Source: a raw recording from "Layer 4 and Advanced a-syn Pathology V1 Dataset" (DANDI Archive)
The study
Alpha-synuclein preformed fibrils, which seed Lewy-like aggregates, were injected into mouse primary visual cortex (V1), and neuronal calcium was imaged there in vivo months later. Thy1-jRGECO1a mice cover the late stage (11-13 months). The files do not say whether a given mouse received fibrils or was a control.

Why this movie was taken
It is one of many recordings collected to follow V1 activity; nobody chose it for what it shows, and it may be uneventful. It shows live mouse 1229 at 12 months after injection, in a run labelled DG (read as drifting gratings); stimulus times are not stored. Two-photon imaging of jRGECO1a, a red calcium indicator in excitatory neurons that brightens when they fire; it does not label aggregates. Left: fluorescence. Right: rise above each pixel's 30th percentile in this clip, black 0% to white +43%; fine speckle is noise and embossed edges are tissue motion. The 59.6 s excerpt has 150 frames, about 0.4 s apart, each averaging 4 raw frames (10 Hz), rigidly aligned and smoothed in time and space, so brief events are blurred. Bleaching is not corrected. Scale is not recorded; the picture may be rotated or mirrored.

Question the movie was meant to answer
Do any cells or small spots change in calcium signal during the run, where, when and how often, and is any change shared across the field?

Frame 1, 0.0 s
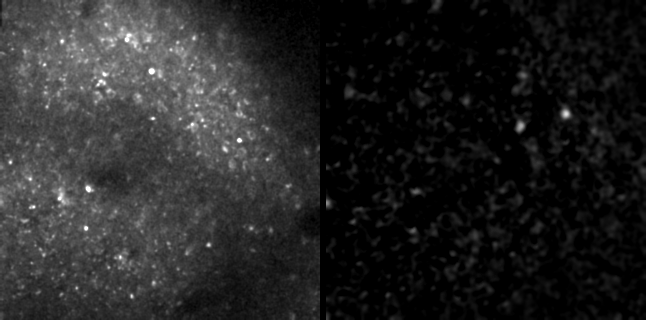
Excitatory neurons of mouse visual cortex carry jRGECO1a here. When one of them fires, calcium enters through voltage-gated channels, binds the indicator and brightens it, and the signal fades over hundreds of milliseconds as pumps and exchangers clear the calcium. Visual cortical neurons normally respond selectively to grating orientation and direction, so healthy activity should be sparse and differ from cell to cell. The run asks how such activity looks a year after injection, when seeded alpha-synuclein could have altered excitability or synapses, although this mouse's treatment is unknown.

At the start the network is mostly quiet. Two compact spots in the brightly labelled tissue stand well above their own baseline, so two small structures, somata or pieces of neurite, probably hold raised calcium from recent firing; one frame cannot show when it began. A fainter patch lies beside a very bright punctum and could be slight tissue motion. The diffuse glow is probably densely labelled neuropil, and the sharp, steady-looking puncta may be indicator trapped in lysosomes, known for jRGECO1a, or lipofuscin in an old brain, rather than active cells or aggregates. The dim zones are probably shadows of overlying vessels or weaker labelling. No field-wide rise is evident.

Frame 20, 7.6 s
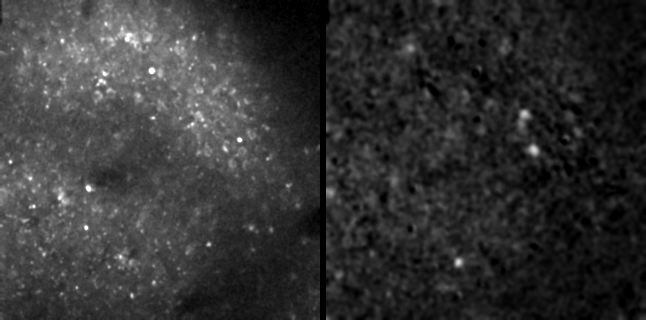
Firing stays sparse and passes between small groups of neurons, while some structures fire again. The two initial spots have faded by 1.2 s, when a structure in the lower tissue and another at the far edge of the labelled tissue are raised. The lower one stays raised until about 4.4 s, strongest near 3.2 s, is weak from 4.8 to 6.8 s and is bright again now, so its calcium was probably largely cleared between two bouts. At 4.0 to 4.8 s the outer-flank spot active at 0 s brightens again, along with several weaker ones. A repeating grating could drive such returns, though spontaneous activity is equally possible. Now two neighbours in the bright band are also raised, one close to an initial spot.

A diffuse rise comes and goes about every 2 s, near 1.4, 3.6 and 5.6 s, and is strongest now. The spacing suggests shared neuropil input, perhaps tied to the stimulus or arousal. Part of the present rise is probably a tissue or focus shift, because puncta elsewhere steady, consistent with trapped indicator or lipofuscin, brighten by about half as much and edges look embossed.

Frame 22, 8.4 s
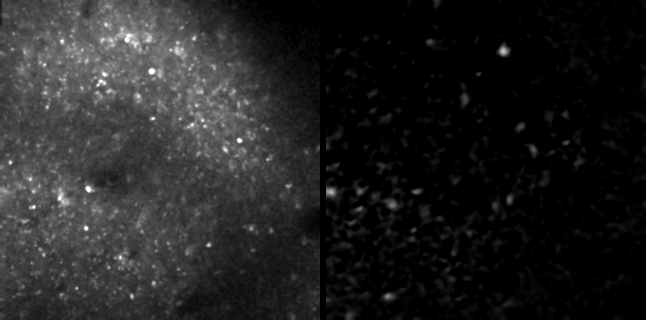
Firing moves to another neuron in the bright band while the earlier group recovers. A compact structure in the upper part of the band, only faintly raised at 7.6 s, rises sharply by 8.0 s and stays high now, and it also brightens in the fluorescence itself. It is probably a soma that has just fired a burst, with calcium entering faster than it can be cleared. The two neighbours are weaker at 8.0 s and barely raised now, and the lower repeating structure fades too, a time course that fits calcium clearance after firing stops. A spot at the field edge, near the lower tissue, stays raised.

The diffuse rise collapses within 0.8 s, most completely in the upper band, while faint patches persist in the lower tissue. Shared neuropil activity could be ending, but the ring-like somata also lose definition, so a focus shift probably explains much of the drop and may exaggerate the fading. The new spot stands out against that dimming, which makes it the more secure event.

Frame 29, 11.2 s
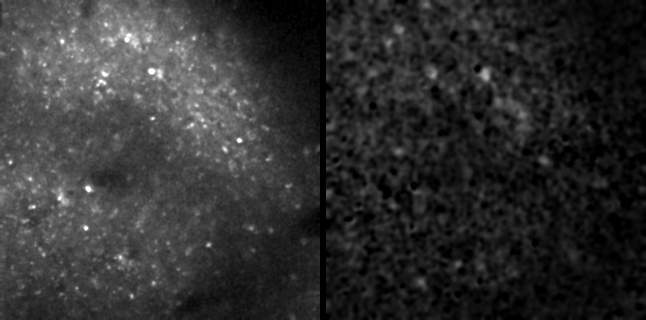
Calcium clears from the upper-band neuron, and after a brief lull a different set of cells takes over. The neuron is much weaker by 8.8 s and undetectable at 9.2 s, so its burst probably ended and pumps and exchangers restored its resting calcium. A compact structure near the tissue's upper edge is raised at 10.4 and 10.8 s but weaker now, while another in the bright band is faint at 10.4 s, clearer at 10.8 s and still raised. The strongest newcomer, a soma-sized patch beside a very bright punctum, appears only now and is visible in the fluorescence too. This makes a real transient likelier there than the motion first suspected.

A diffuse rise is faint at 9.6 s and spreads across the field now, perhaps shared neuropil input. Many bright puncta remain dark within it, as expected if they hold calcium-insensitive material, but the fluorescence also looks softer, so blur or a focus change could produce both effects.

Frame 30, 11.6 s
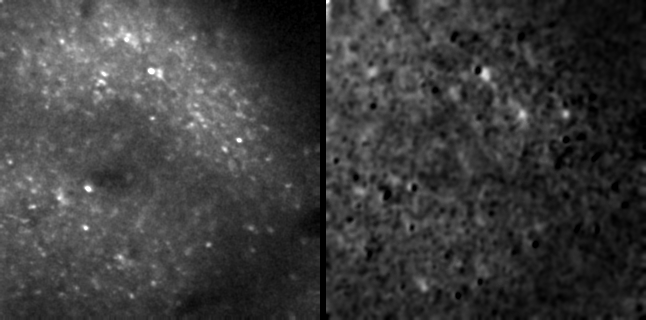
Activity turns over again within 0.4 s, but one neuron keeps its calcium high. The soma-sized patch beside the very bright punctum stays strongly raised and is still visible in the fluorescence. It lies on the same side of that punctum in both frames, while the motion edges on puncta in the lower tissue change direction, so a real calcium transient is now the better reading. Its firing has probably continued, or its calcium has not yet cleared. Its neighbour in the band and the structure near the upper edge have dropped into the background. Farther along the band, a loose raised area has become a compact spot, probably a soma or neurite just starting a transient. At the band's outer flank, the spot already active at 0 and 4.4 s, and weakly near 8.4 s, rises again. Its returns fall about 4 s apart, as a cell driven by a repeating grating might show. A small patch in the lower tissue remains raised.

The diffuse rise strengthens across most of the field while the image softens markedly and the steady puncta lose about a tenth of their light. Blur could dim the puncta but would not raise the whole field, so shared neuropil input is likely, though a move to brighter tissue at another depth remains possible.

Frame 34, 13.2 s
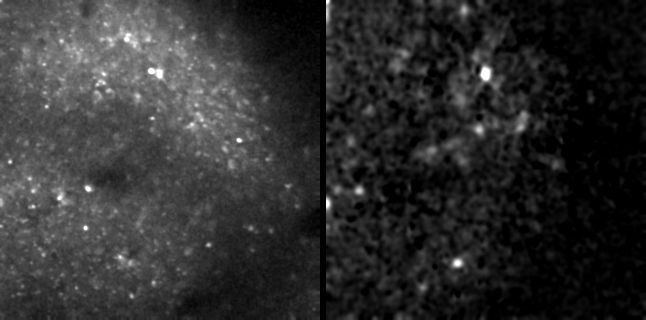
The neuron beside the very bright punctum drives its calcium higher and holds it there, which suggests repeated spiking rather than slow clearance of one burst. It climbs through 12.4 s and stays strongly raised now, about 2 s after it appeared; in the fluorescence it now rivals the punctum. A small adjacent structure rises at 12.0 s, peaks at 12.4 s and is gone now, so activity there is not uniformly sustained.

Elsewhere, a spot in the left lower tissue brightens from 12.0 s and weakens now, while the cell farther along the band peaks near 12.4 s and is fading. The repeating lower-tissue structure, active near 3.2 and 7.6 s, is faint at 12.8 s and bright now, its third clear bout. The outer-flank cell, near its peak at 12.0 s, has cleared by now. These staggered time courses show that each cell also fires on its own, within any shared event.

The diffuse rise drains away, most strongly on the outer flank, as puncta and some ring-like somata sharpen. Shared input may have ended, but a focus change probably contributes.

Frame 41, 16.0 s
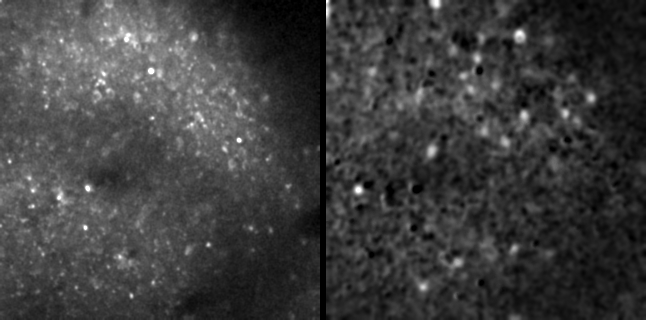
The sustained neuron stops firing and its calcium clears, while activity passes to other cells. The neuron beside the very bright punctum stays high through 14.0 s, weakens at 14.4 s and is gone by 15.2 s, so its transient lasted about 3 s and then reversed, unlike a persistent calcium overload. The cell farther along the band, which had been fading, surges from 13.6 s to a peak at 14.4 s and then decays slowly, suggesting a second burst. Near the tissue's upper edge, a round, ring-like soma is strongly raised by 15.2 s and only slightly weaker now; its ring fits indicator in the cytoplasm around a dimmer nucleus.

The bright lower-tissue structure dips at 14.4 s, recovers at 15.2 s and fades now. That dip coincides with softer focus, so two bouts are uncertain. The left lower-tissue spot rises again from 15.6 s, the outer-flank cell fires again, and a new patch appears on the band's inner flank. More structures are raised together than at any earlier time, and the diffuse signal peaks again, about 4 s after its 12.0 s maximum. This suggests a widely shared drive, although sharpening focus may reveal some of the weaker spots.

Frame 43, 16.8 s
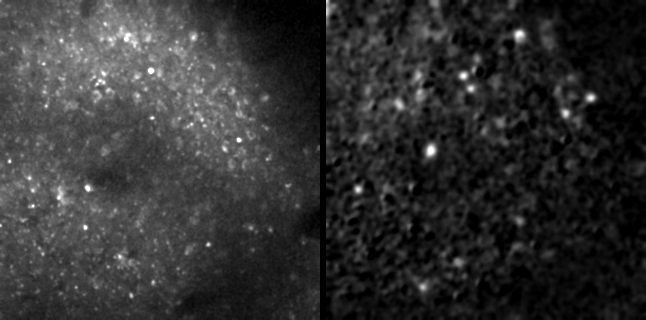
The neuron on the band's inner flank, only moderately raised at 16.0 s, now fires strongly: its calcium jumps by 16.4 s and holds there. It lies in the weakly labelled zone and also shows as a small soma-sized patch in the fluorescence. This fits a burst, with calcium entering faster than pumps and exchangers remove it, though a shared drive such as a preferred grating cannot be told from spontaneous firing.

Two close neighbours beside a bright punctum in the upper band rise together by 16.4 s and stay up, perhaps through common input, or because they are parts of one cell. The ring-like soma near the upper edge and a pair on the outer flank also remain raised, while two mid-band spots and the left lower-tissue structure decline.

The diffuse signal falls by 16.8 s, partly perhaps from a tissue shift, yet these compact cells stay bright. Their calcium is therefore controlled individually, not simply by whatever changes the field as a whole.

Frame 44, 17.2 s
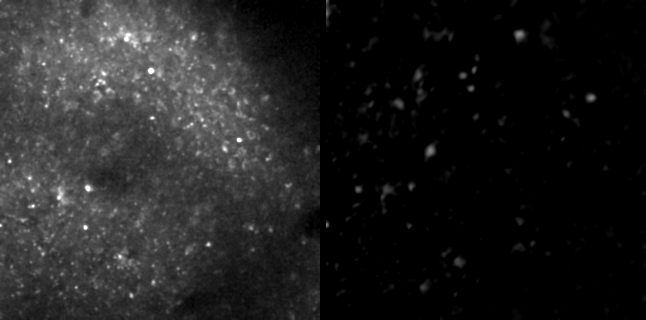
The network begins to quieten together. Within 0.4 s nearly the whole field drops below its own baseline and the raised cells weaken while staying in place. A loss of light, or a large move in depth, would dim everything, but the steady puncta keep their brightness to within about 1% while the tissue around them has lost about 12% since 16.4 s, and the picture stays as sharp. The better reading is therefore a real fall in calcium shared by the neuropil, perhaps as a common visual or arousal-linked drive ends. jRGECO1a signals in Thy1 mice halve in under 200 ms (PMC6181368), so 0.4 s is long enough. A slight sideways shift also occurs and can explain the streak in the left lower tissue.

Some cells have not yet cleared. The inner-flank neuron remains the strongest, and the ring-like soma near the upper edge, the two close upper-band neighbours and the outer-flank pair all stay above baseline. Because the surrounding neuropil has darkened beneath them, their own calcium has probably fallen less than the overall dimming suggests. A lower-tissue patch fades less than most, perhaps because its calcium is holding or rising.

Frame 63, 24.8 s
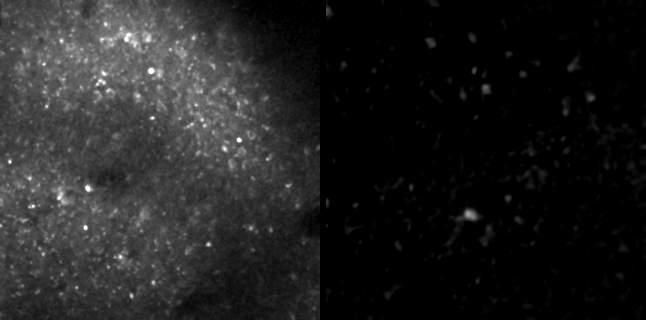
Firing stops almost everywhere and then restarts in other cells. At 17.6 s the diffuse signal reaches about 11% below its usual level and no followed cell is clearly active. The inner-flank neuron is gone by 18.4 s and does not return when the field brightens at 19.6 s, so its burst had truly ended. In the upper band, a short elongated structure flares at 20.0 to 20.4 s, among the brightest in the field, and vanishes by 21.2 s; the tail on one side suggests a neurite or a tilted soma.

A left lower-tissue structure rises near 19.6 s and bursts strongly near 23.2 s. A lower-tissue cell that was weakly active at 4.4 s shows a loose, ring-like rise at 23.6 s, peaks near 24.4 s and is still raised now as the field dims, also in the fluorescence; a faint streak beside it could be a dendrite. The outer-flank cell fires near 20.4 and 24.0 s, about 4 s apart like its bouts near 12 and 16 s, which fits a repeating grating.

The diffuse signal rises near 19.6, 22.4 and 24.0 s while puncta and sharpness barely change, so shared neuropil calcium is the likelier source.

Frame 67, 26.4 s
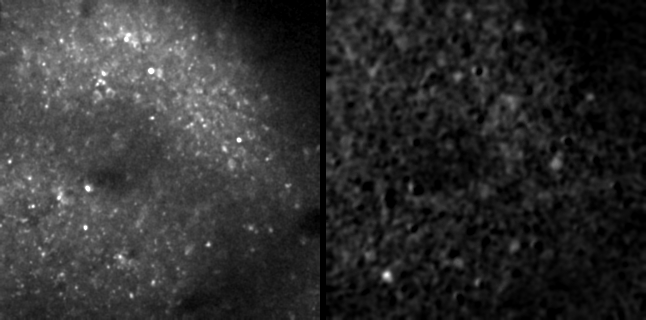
The lower-tissue neuron's burst ends quickly, and firing passes to other cells. Its calcium signal falls sharply by 25.2 s as the whole field dims, but it does not return when the field brightens, so pumps and exchangers have probably cleared the calcium. A soma in the upper band starts faintly at 25.2 s, peaks near 25.6 s and is lost in the background now, a much shorter transient than the 3 s one seen earlier. The left lower-tissue structure that burst near 23.2 s is faint at 25.6 s, jumps by 26.0 s and is still raised now, a second burst about 3 s after the first. A soma-sized cell at the lower end of the band climbs more gradually and is clearest now.

The patch beside the very bright punctum rises at 25.6 and 26.0 s, then fades, but both flanks brighten, so a small shift of the tissue may contribute.

The diffuse signal grows over about 1 s. Shared neuropil input is likely, although ring-like somata soften slightly, so a focus shift may add to it.

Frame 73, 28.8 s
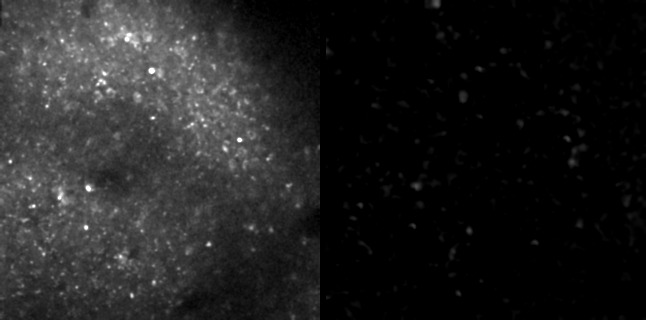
A neuron at the inner edge of the upper band fires a growing burst. Its calcium is faintly raised at 26.8 s, climbs through 27.6 s and peaks near 28.0 s, and its soma brightens in the fluorescence too. This ramp over about 1 s suggests repeated spikes adding calcium faster than it is cleared. A thin link joins the soma to a smaller spot that brightens with it, perhaps its dendrite carrying calcium, although a second active cell is possible. Two familiar structures peak with it at 28.0 s: the upper-band neuron that burst at 8.0 s and a mid-band spot active at 0 s. Cells that recur and then coincide suggest common drive, perhaps a repeated stimulus. The left lower-tissue structure is nearly gone by 26.8 s, and the lower band cell by 27.2 s.

From 28.0 to 28.8 s almost the whole field falls below baseline, by about 8% in the tissue, while the steady puncta keep both their brightness and their sharpness. A loss of light or focus would have dimmed them, so shared neuropil calcium has probably fallen. The inner-edge soma remains visible, so its calcium is probably not fully cleared.

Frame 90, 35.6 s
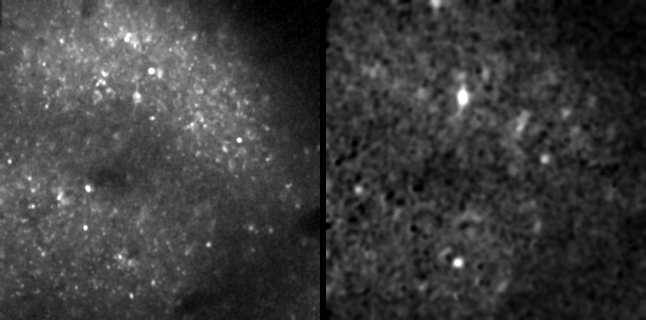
The inner-edge neuron recovers and fires again, ending with its strongest transient so far. Its calcium is still slightly raised at 30.0 s, undetectable at 31.2 s, moderately raised at 32.0 s, low again at 33.2 and 34.4 s, then very high now, with its soma bright in the fluorescence. Separate bouts, each followed by clearance, fit better than a lasting overload. The main ones, at 28.0, 32.0 and now, come about 4 s apart, and the outer-flank cell also fires at 32.4 s in its own 4 s series. A repeating grating is the likeliest pacemaker, though an internal rhythm is possible. Thin extensions now leave the soma on opposite sides, strengthening the earlier dendrite reading.

Other cells keep different times. A far-left lower-tissue structure peaks near 30.8 s, is quiet at 32.0 s, peaks again near 34.8 s and is gone now. A cell in the left lower cluster, active at 20.4 s, peaks near 32.4 s, and the outer-flank cell's partner at 34.4 s. The repeating lower-tissue structure is bright now.

The diffuse rise now spans most of the field. The fluorescence is slightly softer, so a focus shift probably adds to the shared neuropil input.

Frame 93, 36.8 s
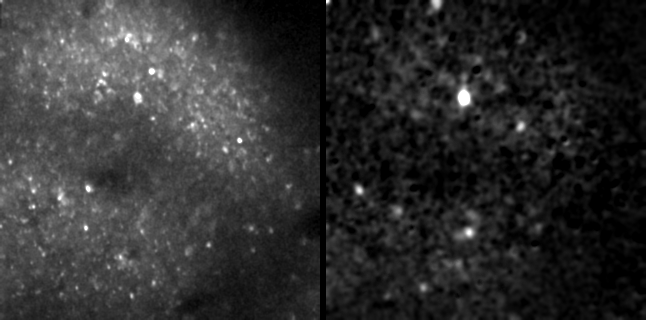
The inner-edge neuron sustains its strongest bout, with calcium entry probably keeping pace with clearance. Its soma signal grows through 36.0 and 36.4 s and remains very high now, and in the fluorescence the soma rivals the brightest puncta. Its opposite extensions, and a small swelling on one, brighten with it and then fade first. Thin dendrites often clear calcium faster than a soma because of their high surface-to-volume ratio, but the simultaneous field dimming could also hide them.

In the lower tissue, the spot bright at 35.6 s weakens by 36.4 s and is gone now, while a neighbour emerges at 36.0 s, strengthens by 36.4 s and stays raised. A left lower-tissue structure also brightens, then declines slightly. A loose mid-band patch becomes a compact spot, perhaps partly through refocusing. The outer-flank cell also fires at 36.0 s, again about 4 s after its last bout.

The diffuse rise peaks at 36.0 s, then collapses by 36.8 s while the steady puncta keep their brightness, so shared neuropil calcium probably fell. The compact signals that outlast it show that individual cells also fire on their own.

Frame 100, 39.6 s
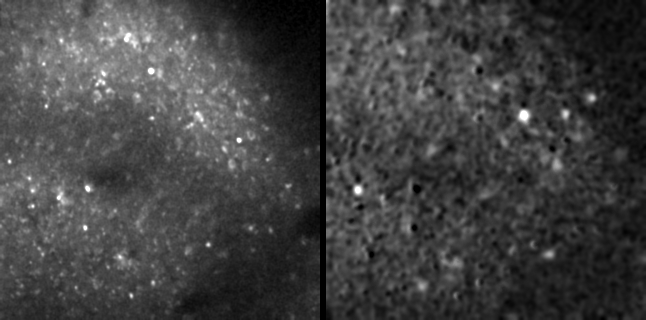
The inner-edge neuron stops its strongest bout and clears its calcium: the soma dims sharply by 37.2 s, is modest by 37.6 s, faint at 38.4 s and lost by 39.2 s. It stays low as the field brightens, so the clearance is real and again argues against lasting overload.

Activity passes along the band. A mid-band structure weakens around 37.2 s, recovers and peaks near 38.4 s, while a close neighbour emerges and takes over by 39.2 s, still strong now. Nearby puncta do not shift comparably, so these are probably two cells or compartments firing in turn. The patch beside the very bright punctum rises only briefly at 37.6 s.

In the lower tissue, one small structure stays modestly raised for about 2 s, while the left structure fades nearly completely by 38.8 s and then surges now, suggesting a new bout. The outer-flank pair also brightens. The diffuse signal rises over 0.8 s, but dark puncta within it again suggest that movement or focus contributes alongside any shared input.

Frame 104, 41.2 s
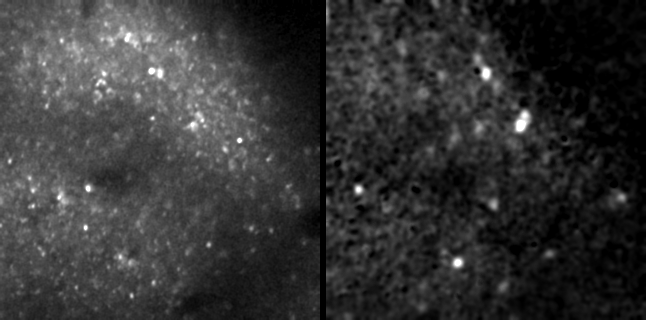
The neuron beside the very bright punctum fires a new strong burst. Its calcium is near background at 40.0 s, jumps by 40.4 s and stays high now, and in the fluorescence its soma nearly matches the punctum. Because it cleared its calcium after its earlier bouts and can still respond this strongly, it is probably bursting intermittently, with no sign of failing to clear calcium.

Farther along the band, the mid-band structure still raised at 40.0 s is joined by 40.4 s by an even brighter one touching it, and both stay up. Seeing them side by side confirms two structures rather than one that moved, though they could be a soma and its dendrite, or two cells sharing input.

In the lower tissue, the left structure stays raised, a spot near the lower edge peaks around 40.4 s and clears, and the repeating structure surges only now.

The diffuse signal peaks at 40.0 s, about 13% above its usual level and the highest of the run so far, 4 s after the 36.0 s peak. The outer-flank pair peaks with it and then fades. Steady puncta do not dim, so neuropil calcium is probably falling, although the steeper loss on the outer flank leaves room for a tilt or depth shift.

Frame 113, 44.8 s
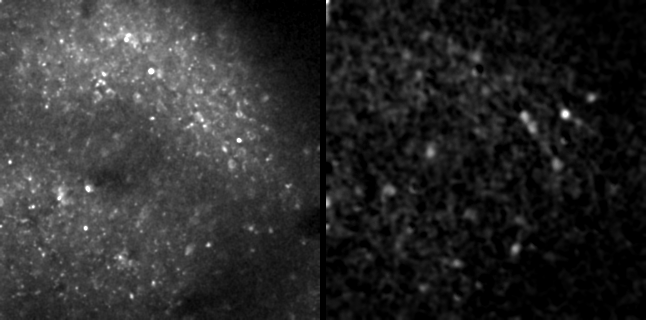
The active neurons shut down at different rates, and a new group starts along the outer side of the band. The cell beside the very bright punctum drops sharply by 41.6 s and is lost by 42.4 s, so this burst lasted only 1 to 2 s and its calcium again cleared completely.

The touching mid-band structures separate in time: the lower one fades first, the upper outlasts it, and only the upper flares again at 44.0 s. This independence favours two cells or separately active compartments. Now a thin line runs from it along the band to another raised patch, possibly a dendrite.

The lower-tissue spot that surged at 41.2 s stays strong through 44.0 s, even as the field dims and recovers, then nearly vanishes. That 3 s plateau probably reflects repeated spiking. The left structure is gone by 43.2 s.

The outer-flank cell starts faintly at 43.6 s and stays bright from 44.0 s, about 4 s after its 40.0 s bout; a soma-sized lower-tissue cell appears only now. The diffuse signal peaks at 44.0 s, also 4 s after its last peak, and then falls, so the field and this cell probably share a repeating drive, most simply the grating.

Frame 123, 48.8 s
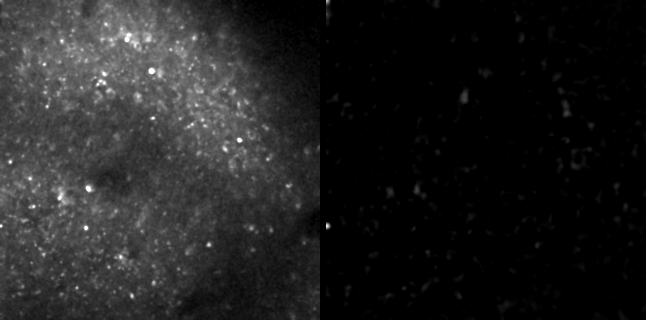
Activity falls to one of its quietest levels, though two familiar structures probably fire again before the final drop. Most of the 44.8 s group is gone by 45.6 s, including the outer-flank spot. The soma at the lower end of the band, faint at 45.6 s, is raised again by 46.8 s, peaks near 47.6 s and then fades, while the mid-band structures joined to it by the thin line stay quiet. This independence weakens the earlier suggestion of a connecting dendrite. An upper-band cell rises at 46.0 s and is fading by 47.6 s. The outer-flank spot and left lower-tissue structure reappear at 47.6 s and strengthen at 48.0 s, keeping the outer-flank cell near its 4 s series.

Patches beside the very bright punctum at 45.6 s coincide with a shifted punctum, so they are not secure firing.

Now nearly the whole field is below baseline, yet somata and puncta stay sharp and the steady puncta keep their brightness. Lost light or a depth change would have dimmed them, so shared neuropil calcium has probably fallen. Traces of the last two structures persist, while an inner upper-band soma, hinted at 48.0 s, stands out slightly and may be starting to fire.

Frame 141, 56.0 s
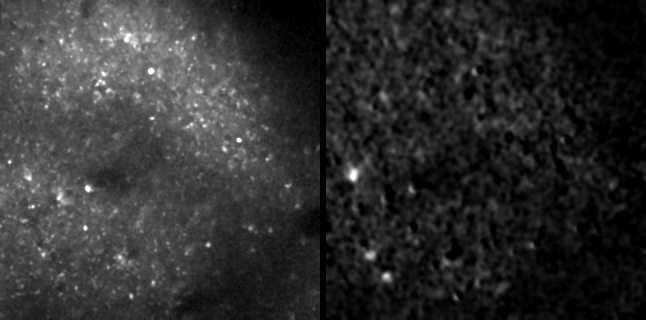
Firing recovers from the lull and gathers in the left part of the lower tissue, where three neighbouring structures follow different time courses. One, probably a soma, is faintly raised at 50.0 s, peaks at 51.2 s and remains raised now, so repeated spikes may be keeping its calcium up. A close neighbour appears at 53.6 s, weakens slightly, and is now the brighter of the two. A far-left cell is bright at 53.6 s, lost at 54.8 s and strongest now, when it also brightens in the fluorescence. The first structure survives the modest dimming at 54.8 s, so the far-left cell probably cleared its calcium and fired again.

Several band cells are raised together at 52.4 s and fade by 53.6 s, perhaps from shared input. The outer-flank cell, which had fired about every 4 s until 48 s, stays silent near 52 and 56 s, as if its drive or its responsiveness had lapsed. The inner upper-band soma suspected of starting at 48.8 s does not develop.

The diffuse signal rises at 51.2 s and again now, but paired bright and dark edges at the very bright punctum show a tissue shift, not renewed firing of its neighbour.

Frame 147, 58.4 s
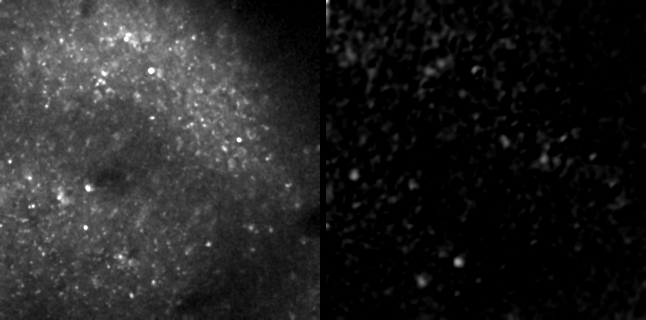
The left lower-tissue group winds down, and a different pair of structures in the lower tissue fires. The far-left cell loses most of its signal within 0.8 s, while the diffuse signal is still high, so its calcium was probably cleared after the burst; only a small residue remains. Its two lower neighbours fade by 56.8 s, as the repeating structure nearer the middle of the lower tissue, last strong at 41 to 44 s, lights up again. It peaks at 57.2 to 57.6 s and then decays, whereas its weaker partner stays modestly raised, so the two are not simply following one shared signal.

In the upper band, a patch near the tissue edge flares briefly at 56.8 s. A loose inner patch becomes a compact spot by 57.2 s and is nearly gone by 58.0 s, perhaps a short burst partly sharpened by refocusing.

The diffuse signal drains over about 2 s, first on the outer flank. That uneven loss again suggests a depth or tilt change, perhaps alongside falling neuropil input, so faint lower-band patches are not secure firing.

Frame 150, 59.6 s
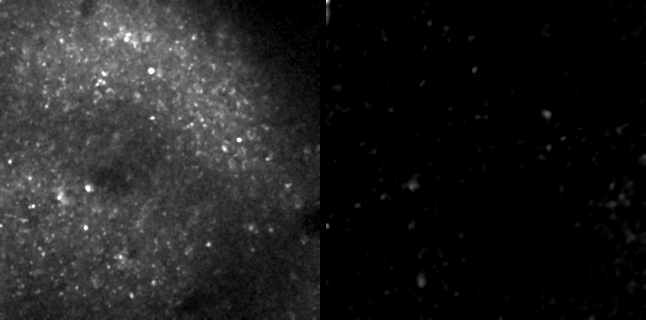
The network ends the run in another lull, with the previously active cells clearing their calcium and one or two others possibly starting. The brighter of the lower-tissue pair loses most of its signal by 58.8 s and is gone by 59.2 s, while its weaker partner persists faintly through the dimming. The far-left cell's residue also disappears by 59.2 s. A compact spot appears toward the band's outer side only in this last frame, too briefly to be secure.

The diffuse signal completes its fall by 59.2 s, far too fast for bleaching. The steady puncta hold their brightness over this last step and stay sharp, so falling neuropil calcium is more likely than lost light. A persistent patch at a bright left lower-tissue punctum is not secure firing, because the very bright punctum keeps an edge on the same side, as a small shift would produce.

Across the run, sparse transients that reverse are well supported. Firing is not one synchronous volley, but it is not wholly independent either: transients cluster about every 4 s, as a repeating grating would pace them. Neither feature shows whether alpha-synuclein altered this circuit.

